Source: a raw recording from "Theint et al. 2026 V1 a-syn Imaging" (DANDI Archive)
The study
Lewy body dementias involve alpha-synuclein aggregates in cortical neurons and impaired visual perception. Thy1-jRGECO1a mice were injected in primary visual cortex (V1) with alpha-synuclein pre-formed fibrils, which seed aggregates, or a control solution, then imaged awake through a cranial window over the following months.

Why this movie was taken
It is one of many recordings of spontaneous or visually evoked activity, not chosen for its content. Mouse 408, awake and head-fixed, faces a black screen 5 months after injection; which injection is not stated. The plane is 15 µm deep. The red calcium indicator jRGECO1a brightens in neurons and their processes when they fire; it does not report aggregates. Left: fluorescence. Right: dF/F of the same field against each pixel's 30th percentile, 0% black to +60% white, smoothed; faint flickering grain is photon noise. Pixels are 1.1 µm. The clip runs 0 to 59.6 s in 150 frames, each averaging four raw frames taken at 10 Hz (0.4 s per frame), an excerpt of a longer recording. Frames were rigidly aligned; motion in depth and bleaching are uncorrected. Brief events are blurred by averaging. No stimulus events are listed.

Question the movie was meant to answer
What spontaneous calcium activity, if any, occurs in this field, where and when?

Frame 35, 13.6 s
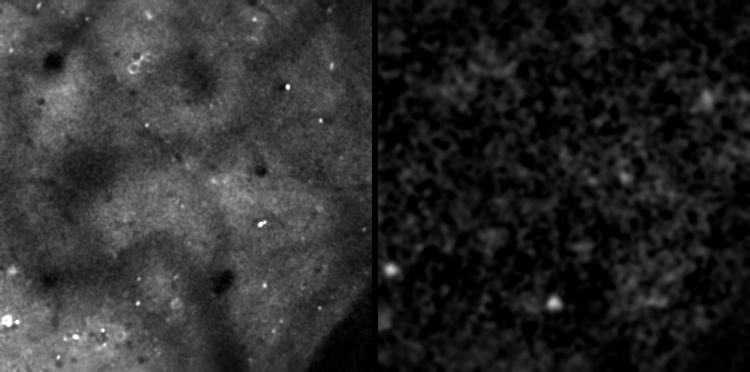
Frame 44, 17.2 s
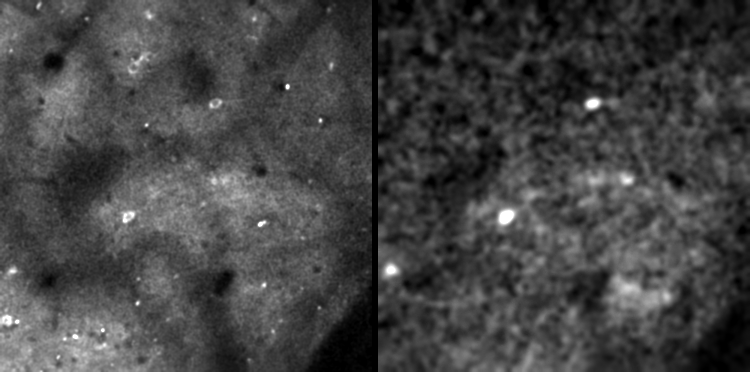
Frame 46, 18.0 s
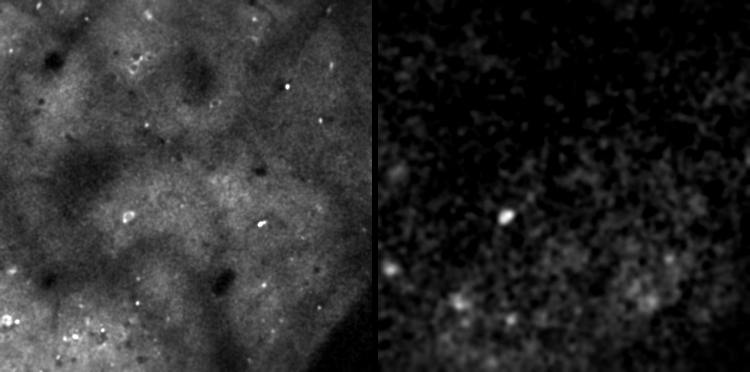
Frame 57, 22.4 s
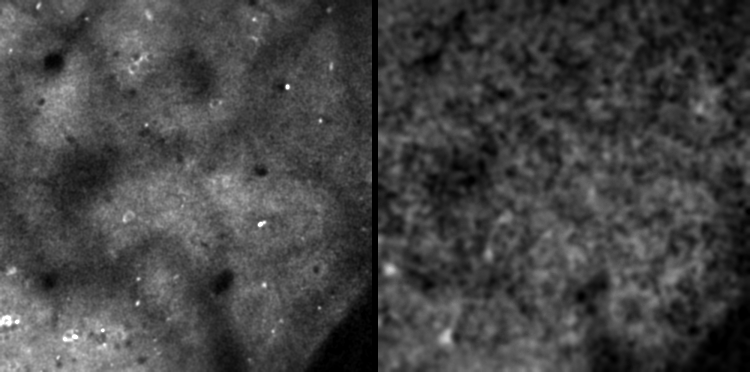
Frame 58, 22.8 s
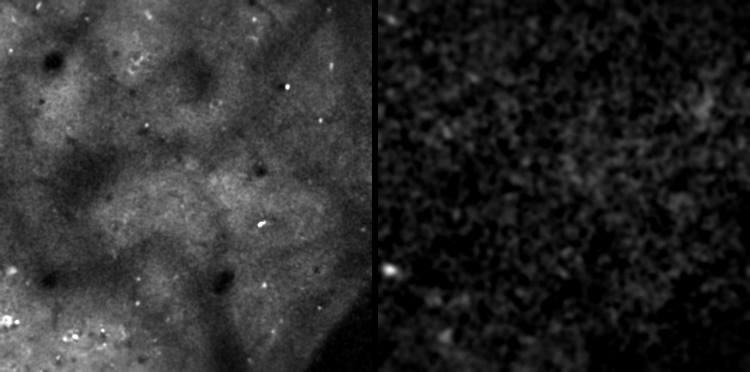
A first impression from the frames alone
A tens-of-micrometres patch of layer 1 lights as a unit and outlasts the field-wide haze. Seen: at 17.2 s a patch roughly 50 µm across exceeds an already high haze. It stays above the fallen haze at 18.0 s and is still faintly visible at 18.4 s, breaking into small spots inside a diffuse glow. A compact cell-sized site fired next to this place at 7.6 s, and a faint ring-like outline lies within it at 23.6 s, when the rest of the field is almost silent. Known: jRGECO1a somatic signals in Thy1 mice halve in under 0.2 s in published work, so about 1.2 s of signal suggests continuing calcium entry, slow clearance or slower kinetics in these processes. Inference: this could be one cell's tuft or axonal arbor, or a local cluster of co-driven processes, perhaps with a sustained dendritic calcium event. The background describes nothing of this scale between a single cell and the whole field.

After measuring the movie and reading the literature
Brief local glow in surface visual cortex
Once in a one-minute clip, a roughly 50-micrometre patch near the brain surface stayed brighter than its surroundings for about two seconds after a field-wide burst, but its parts did not all follow the same time course, so ordinary local background activity is more likely than one cell or a new kind of event.

What cannot be tested comes first. One averaged, single-plane, single-channel minute cannot say which processes glowed or why the glow lasted, and a test of local coupling outside the event was not robust: the halves correlate 0.61, but 0.34 after drift and motion removal, which 10.8% of 223 control pairs equal or exceed.

What is seen is one event. At 17.2 s a burst brightened most of this shallow field. Beside a vessel near the dark corner, an area about 55 µm across rose further and stayed bright as the haze fell: about 12% at frames 44 and 46 and 9% at frame 47, with noise of 2.8%. None of 23,944 control tile-times matched its five-frame excess, although the region was selected on this event and comes second once slow drift is removed. It is visible in fluorescence. Lateral motion and gradients leave most of it; axial tilt is not excluded. Averaging and smoothing blur it but would not create it.

"Lights as a unit" is doubtful. The western part jumps and decays while the centre climbs for a second. Only 1 of 294 control pairs is as asynchronous at that moment, but the other two pairings of subregions do not differ beyond noise. The cell-sized site of 7.6 s does not join at onset, and the 23.6 s ring is weak at patch scale.

Duration is mixed evidence. Of five compact sites bright at frame 44, two kept at least 35% of their signal into frames 46-47. The patch kept 76%, more than any of them, so its persistence does stand out. Its western part alone kept about 36%, which suggests staggered activation rather than slow clearance, but that is inference. The quoted half-decay under 0.2 s comes from layer 2/3 neurons in anaesthetised mice and need not apply to layer 1 processes in an awake animal.

One of five other movies shows a comparable diffuse patch (mouse 899, frames 16-18); none is known to be at this depth.

The best account is a local excess of ordinary neuropil activity from several neurons, about 60%. A single tuft remains possible, though branches of one tuft usually move together. The nearest paper opened reports distance-dependent neuropil correlation in V1 layer 2/3; only a single spontaneous, shallow example is left as new. The mouse's injection is unknown and the preprint was unreadable, so nothing here bears on alpha-synuclein. A modest lead at most.

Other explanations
1) One neuron's tuft or axonal arbor, about 17%. For: west-south and centre-south time courses do not differ beyond noise; tuft events over 100 µm are common in L1. Against: west-centre asynchrony, whereas branches of one tuft correlate at r>=0.92; no branches resolved.
2) Axial movement or tilt beside the vessel and window edge, about 11%. For: adjoining vessel, concurrent x-shift, slow rise beforehand. Against: most signal survives regression; r=0.07 with x-shift outside the event.
3) Blurred light from a neuron or trunk just below, about 8%. For: diffuse glow. Against: several spots and a changing pattern. Not testable in one plane.
4) Slow clearance or continuing calcium entry specific to these processes, about 3%. For: the patch keeps 0.76 against at most 0.47 in five compact sites. Against: its west part decays like some compact sites, and 0.4 s averaging cannot separate kinetics from repeated firing.
5) Noise, averaging or display, <1%. Averaging four frames and smoothing blur timing and edges but would not make a multi-frame local excess that is also in the fluorescence panel; 30th-percentile scaling fixes one baseline per pixel and is not specific to these frames. The 60 s excerpt does prevent testing recurrence.

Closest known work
Nearest opened: PMC5519560 (passages read). Neuropil patches in mouse V1 L2/3 are highly correlated, and those under 60 µm apart more so than distant ones. Same: local structure on shared neuropil. Differs: L2/3, OGB/GCaMP6s, gratings. Left as new: only one spontaneous, shallow, jRGECO1a example outlasting the haze.
PMC6974354 (passages read): V1 L5 tufts, widespread correlated transients, also in darkness; 3% branch-specific. Differs: identified single neurons, GCaMP6.
PMC11677229 (passages read): tuft-wide events >100 µm in barrel cortex L1. Differs: sparse L5 label, task.
PMC6181368 (passages read): Thy1-jRGECO1a half-decay 110-180 ms in L2/3 V1 neurons of anaesthetised mice. Supports the cited figure, not its transfer to awake L1 processes.
PMC4846379 (passages read): AAV jRGECO1a half-decay 390 ms.
PMC8643497 (passages read): transient kinetics unaltered in a fibril-seeding mouse, somatosensory L2/3, GCaMP6s.
PMC5412764 (calcium passages read): fibril/overexpression spine pathology; no comparable event in those passages.
PMC11888233, PMC11033472 (openings only): modular L1 in mouse V1; not opened.

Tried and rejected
Static-spot brightening as global gain or motion: 12-13% rise in small boxes at frame 44 for three spots scatters after local background subtraction.
Vessel narrowing: dark area noisy (332-400 px, median 357, sd 24), no clear step.
Recurrence: weaker ROI rises at frames 31 (9.1%, z 3.2) and 40 (6.1%, z 2.1); pattern correlation with frame 44 is 0.28 and 0.46, against a 99th percentile of 0.34 for frame pairs. Frame 40 may share the pattern, but a slow local rise was already present then; not decisive.
Unit-like coupling: strong at first, not robust.
My earlier statement that the patch persists no longer than neighbouring sites: withdrawn for the patch as a whole.

